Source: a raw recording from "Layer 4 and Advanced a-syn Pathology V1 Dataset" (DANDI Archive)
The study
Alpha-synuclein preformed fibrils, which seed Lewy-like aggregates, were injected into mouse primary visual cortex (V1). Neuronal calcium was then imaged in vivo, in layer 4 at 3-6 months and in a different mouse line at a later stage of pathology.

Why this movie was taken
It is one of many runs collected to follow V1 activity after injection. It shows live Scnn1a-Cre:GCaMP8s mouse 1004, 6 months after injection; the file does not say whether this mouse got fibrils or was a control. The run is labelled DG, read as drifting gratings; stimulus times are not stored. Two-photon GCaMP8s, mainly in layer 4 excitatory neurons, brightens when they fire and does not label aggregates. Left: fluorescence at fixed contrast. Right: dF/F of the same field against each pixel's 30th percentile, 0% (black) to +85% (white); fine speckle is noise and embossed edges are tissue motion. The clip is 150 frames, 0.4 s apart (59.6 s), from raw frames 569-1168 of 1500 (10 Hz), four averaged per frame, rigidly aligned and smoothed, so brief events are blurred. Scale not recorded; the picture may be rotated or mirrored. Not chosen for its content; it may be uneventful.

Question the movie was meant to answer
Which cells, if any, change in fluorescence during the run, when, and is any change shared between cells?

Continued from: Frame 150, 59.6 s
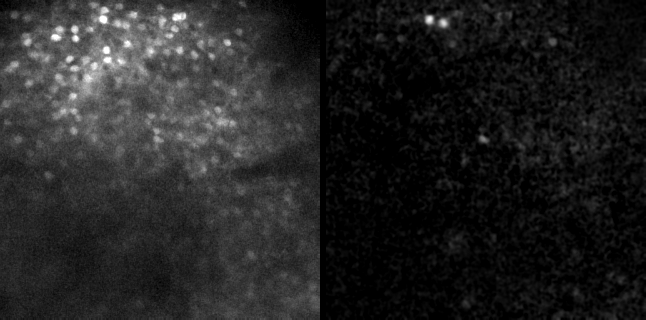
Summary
Layer 4 excitatory neurons turn thalamic and local excitation into spikes. Calcium entering with each spike brightens GCaMP8s until pumps and buffers clear it. Over 59.6 s, activity stayed sparse and passed between small, changing sets of neurons. The cell that led at 0.0 s fired again for about five seconds from 4.4 s. A pair in the dense cluster was active at 0.4–3.2 s. At 10.4–12.8 s several cluster cells came on, including an edge neuron with visible branching processes. A soma at the cluster's far edge was then active from about 11 to 22 s, while margin and distant neurons joined at 12.8–17.2 s and faded at different times; a distant group switched on together at 21.2 s. One neuron dominated from about 40 to 56 s, pausing and rebounding, so it probably spiked repeatedly. A neighbouring pair was intense by 58.8 s. Irregular diffuse rises, for example at 2.0–2.8, 4.8–8.8, 21.2, 28.4, 39.2, 42.4, 50.8 and 53.2 s, probably reflect shared neuropil input. The tissue moved most at 8.4–13 s, by up to nearly half a cell body, which makes weak changes there unreliable; later shifts stayed within about a tenth of a cell body.

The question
The movie answers this partly. Which cells change and when is clear for the strong, compact responders: the far-edge soma (17.2 s), the dominant neuron (44.8 s), the lower-cluster soma (53.2 s) and the late pair (58.8–59.6 s), all bright in raw fluorescence too. Sharing is less clear. Small groups overlapped, such as margin neurons at 14.8–17.2 s, the distant group at 21.2 s and the late pair, but onsets and decays usually differed. After subtracting local neuropil, no frame had more than about a quarter of the detected somata raised. The diffuse rises were the most widely shared change: raw fluorescence rose by similar fractions in labelled and poorly labelled tissue, and most somata rose a little less than their surroundings. Similar rises occur in a spontaneous-activity run from another mouse, so they need no grating. Without stimulus times, no response can be tied to a grating, and with unknown treatment nothing here bears on synuclein pathology.

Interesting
First, a few neurons stayed active for 7–15 s while others faded within seconds. This could mean strong tuned drive, recurrent excitation or hyperexcitability. I am fairly sure of the long elevation, but not its cause. Spike inference, repeated grating trials and comparison with known fibril and control mice would test it.

Second, neuropil probably rose repeatedly across the field. In other work on mouse V1, neuropil is far more coherent than cell firing and leaks into somata (PMC5519560), which fits the small rise of most cell bodies here; whether they were below threshold cannot be read from it. My confidence is moderate because axial shifts or a change in overall brightness could mimic part of it. Pupil, running and stimulus records, with a calcium-independent reference label and axon-targeted GCaMP, could separate the causes.

Third, neighbours sometimes became active together but diverged: the dominant neuron's partner weakened early (40.0–42.0 s), whereas the late pair stayed matched (58.8–59.6 s). This hints at local shared input with unequal gain. My confidence is low from few events. Correlation against distance over the full run, after neuropil correction, and paired recordings or holographic stimulation would test it.

